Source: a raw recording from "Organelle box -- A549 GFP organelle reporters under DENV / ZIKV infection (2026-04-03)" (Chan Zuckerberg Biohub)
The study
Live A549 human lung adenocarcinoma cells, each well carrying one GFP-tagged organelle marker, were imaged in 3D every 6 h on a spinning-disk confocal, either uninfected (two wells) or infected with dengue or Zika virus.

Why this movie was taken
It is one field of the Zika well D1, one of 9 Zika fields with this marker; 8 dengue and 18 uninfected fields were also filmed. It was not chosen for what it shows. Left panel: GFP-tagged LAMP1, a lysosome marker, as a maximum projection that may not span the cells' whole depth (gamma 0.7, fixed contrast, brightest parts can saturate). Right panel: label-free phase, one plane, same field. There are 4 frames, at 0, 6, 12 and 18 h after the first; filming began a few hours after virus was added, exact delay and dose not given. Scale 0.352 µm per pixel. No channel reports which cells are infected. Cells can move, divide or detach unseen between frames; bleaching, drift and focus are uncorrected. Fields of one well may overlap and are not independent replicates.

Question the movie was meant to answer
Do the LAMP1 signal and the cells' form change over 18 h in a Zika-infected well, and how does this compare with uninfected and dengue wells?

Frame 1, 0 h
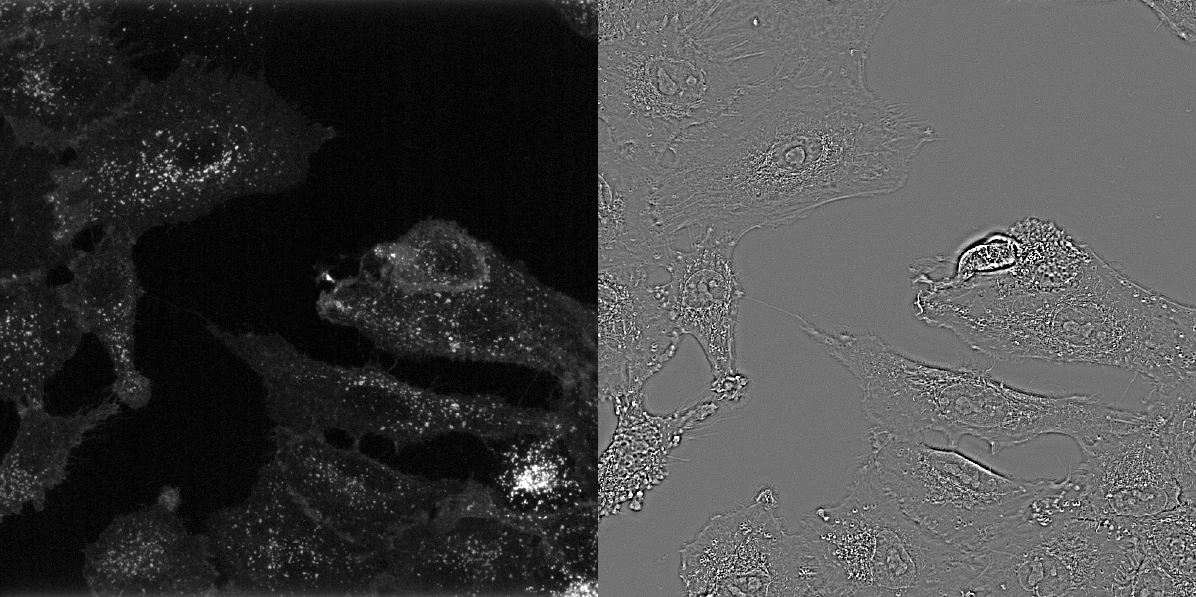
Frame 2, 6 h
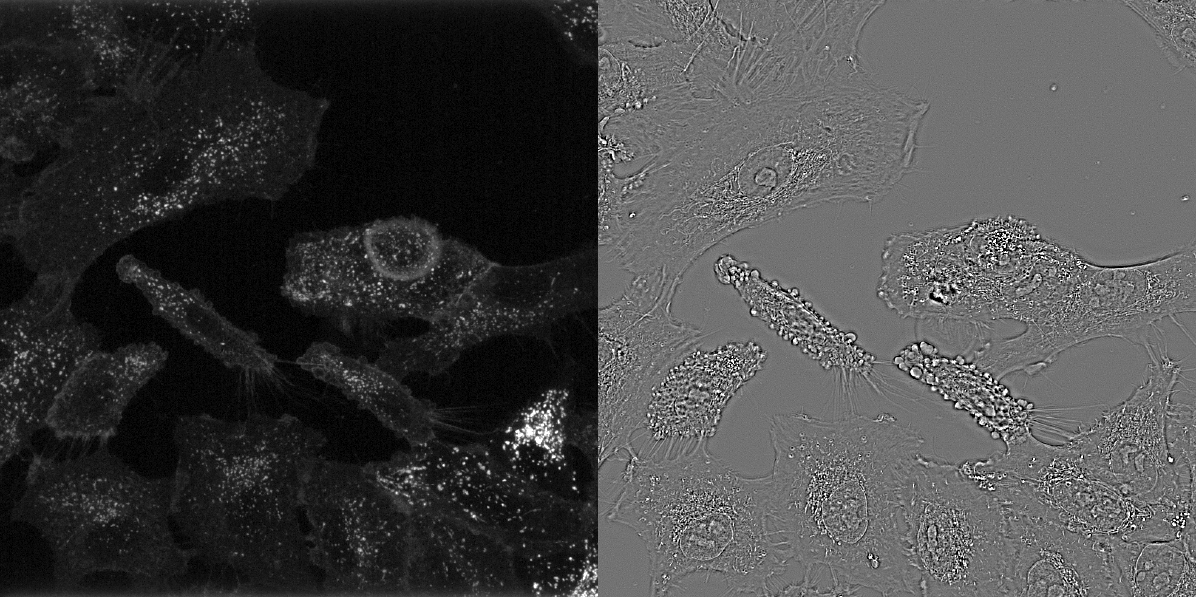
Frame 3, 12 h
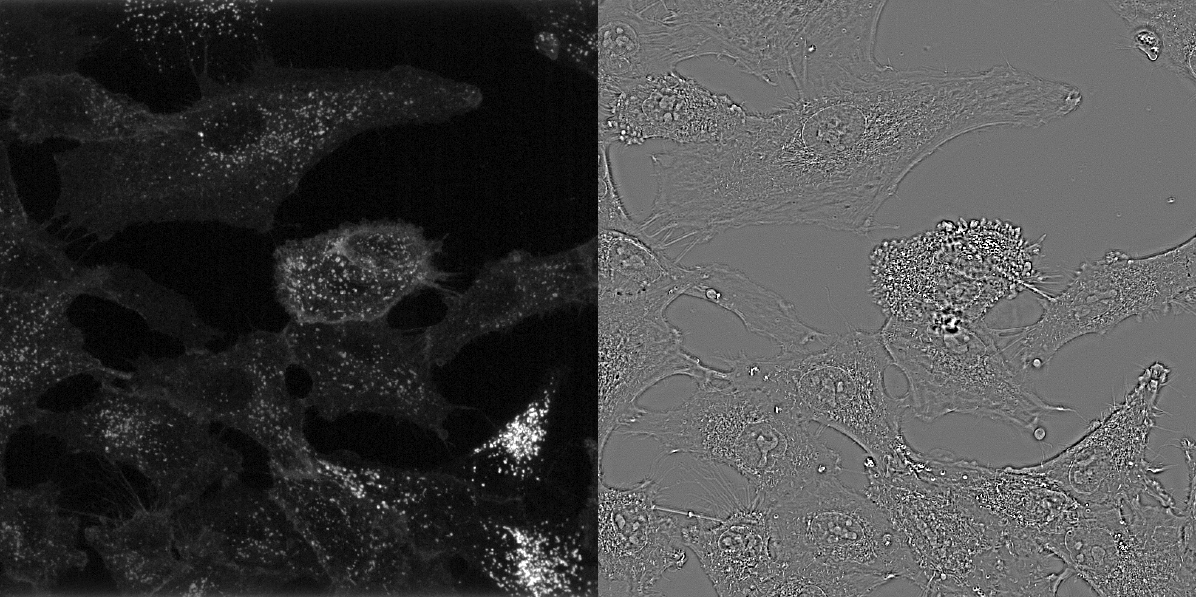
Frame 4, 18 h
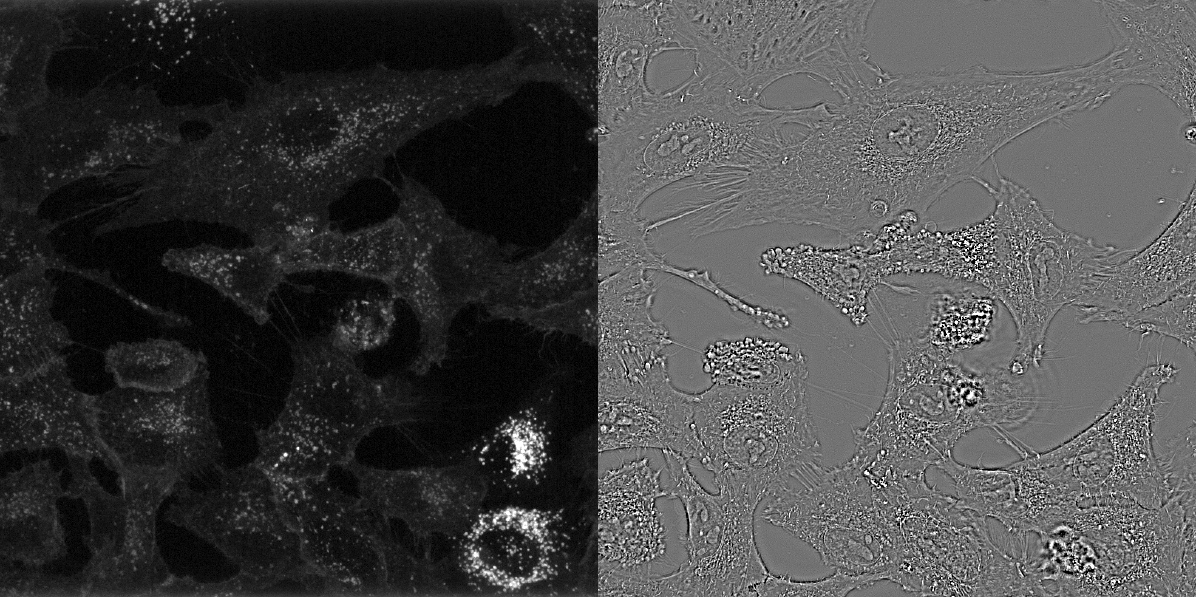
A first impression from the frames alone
Very bright lysosomes without matching surface LAMP1 haze, which simple overexpression may not explain. Seen: the cell carries a dense, saturated cluster of LAMP1 puncta in all four frames. The thin cytoplasm and edge around the cluster look as dark as bare substrate, or nearly so, at 6-18 h, although phase shows a spread cell with a process there. Dimmer neighbours have a visible haze outlining the whole cell. Established: LAMP1 overexpression usually raises the cell-surface pool as well as the lysosomal one. Inference: the ratio of puncta to haze seems reversed, so uneven expression alone is a weak explanation. Alternatives are a cell with little or no reporter but autofluorescent (lipofuscin-like) granules or ingested fluorescent debris, a cell that has accumulated lysosomes or slowed their turnover, or one with different LAMP1 sorting. If the signal is not GFP, this cell would bias any LAMP1 intensity measurement.

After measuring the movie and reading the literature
Bright lysosome cells lack the usual surface glow
A few cells in this lysosome-reporter line have very bright granules but almost none of the faint whole-cell glow that outlines their neighbours, so their brightness may not report the lysosome marker in the usual way.

The cause of this pattern cannot be tested here: there is one green band, no untagged cells and no raw stacks. What can be tested is whether the pattern exists, and it does.

LAMP1 sits mainly on lysosomes, with some on the plasma membrane. Most cells in this A549 line show puncta plus a haze that outlines body, edges and filopodia; I infer that the haze is largely surface LAMP1-GFP. The first reader's cell has puncta at least 2.5 times brighter than the rest of its field, with 23-41% clipped. On exposed processes of the same cell, confirmed in phase, haze above substrate is about 15% of a neighbour's at frames 2 and 4. Less favourable patches give 39% (frame 4) and about 60% (frame 3), and frame 1 has no clean patch. So the haze is strongly reduced, not absent.

The pattern repeats, but not in every bright cell. Of 12 bright-cluster cells in six movies, judged by eye, 7 have clearly low haze, 3 are unclear and 2 have normal haze. The normal ones matter: the ZIKV_2 cell keeps a lamella at 38.7 against substrate 6.6, so display and processing do not erase haze beside bright puncta, and ordinary high expression looks different. A projection that misses thin membrane is not fully excluded.

Five of the seven are in ZIKV_7, one in the main field and one in a dengue field. Low-haze interior area is raised in two Zika fields (1.7-5.3%) but not in the third from the same well (0.2-0.8%, as in controls). With cells present at the first frame, and two uninfected fields of eighteen opened, no virus effect can be claimed. Four of five in ZIKV_7 lie in two pairs, which suggests but does not show sharing by sisters.

For the cause, I favour, at slightly under even odds, cells with little reporter whose lysosomes carry other fluorescent material. Against it, the granules match ordinary puncta in width, and in fading in two fields, though they fade faster in DENV_7. The main competitor is true LAMP1-GFP with altered sorting, turnover or integration; the sorting defects I read about push LAMP1 towards the surface instead.

Nothing in the record describes this, and no paper was found. The nearest result opened is an autofluorescent glioblastoma subpopulation. The practical point is a caution: boxes round one to three such cells hold 91-98% of clipped pixels in the fields measured, though only 7-19% of total intensity. Bright-pixel measures of LAMP1 should be gated on haze.

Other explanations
1. Genuine LAMP1-GFP in a subclone with different sorting, turnover or reporter integration: about 35%. For: persistence, pairs, fading and width like ordinary puncta. Against: must explain brighter puncta and much lower haze together; untested.
2. Simple uneven overexpression: about 5%. It does fit the 2 of 12 bright cells that keep haze (ZIKV_2, uninfected1_5), but not the 7 low-haze ones.
3. Virus effect: about 5%. For: low-haze share of cell interior, edges eroded away, is 1.7-5.3% in ZIKV_4 and 3.8-4.9% in ZIKV_7, against 0.2-0.8% in the two uninfected and 0.4-1.0% in DENV_7. Against: ZIKV_2, same well, is at baseline (0.2-0.8%); cells already present at frame 1; one in a dengue field; one Zika well, fields may overlap, infection unmarked.
4. Projection, focus or processing: about 5%. The maximum projection may miss part of the cell's depth and could lose thin membrane; display gamma and the black point compress low signal. Against: the bright ZIKV_2 cell keeps its haze (38.7 against substrate 6.6) and neighbours' filopodia show beside the dark cell. Raw stacks were not available, so not fully excluded.
5. A contaminating different reporter line: about 5%. Not testable here.

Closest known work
Nearest: PMC7920313 (opened at passages): a glioblastoma subpopulation is autofluorescent under 488 nm, largely through ABCG2-mediated riboflavin. Same: a green autofluorescent minority of tumour cells exists. Differs: glioblastoma, no LAMP1 reporter, lysosomes not shown in the passages read.
PMC13193097 (opened at passages): loss of Arl8b or AP-3 sends LAMP1 to the surface. Same: surface and lysosomal LAMP1 can be uncoupled. Differs: opposite direction, engineered loss.
PMC13102219 (opened at passages): overexpressed LAMP1/Rab11 reporters distribute aberrantly. Same: reporter level changes location. Differs: Rab11 overlap in HeLa, not missing haze.
PMC10990177 (opened at passages): perspective on lysosome states and limits of single markers; does not describe this.
What is left as new: only the description of bright-puncta, low-haze cells in this A549 LAMP1 line. None of the papers opened reports it; the search was limited to ten queries.

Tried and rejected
Fading: not decisive; clipping, division, no bleaching control, and fields disagree.
Punctum width: does not separate the classes.
Automated ring haze and lightly eroded low-haze area: rings include neighbours and much of the area is cell edges; replaced by the heavier erosion of a check.
Main nuclear patches, ZIKV_7 frame 1 pair patches and second-cell nucleus: contaminated by puncta or blur; reported but not used.
Haze of all 12 cells by patch: not done; classification is by eye, by one observer who was not blinded.
A sixth movie, uninfected2_4, was refused by the limit.

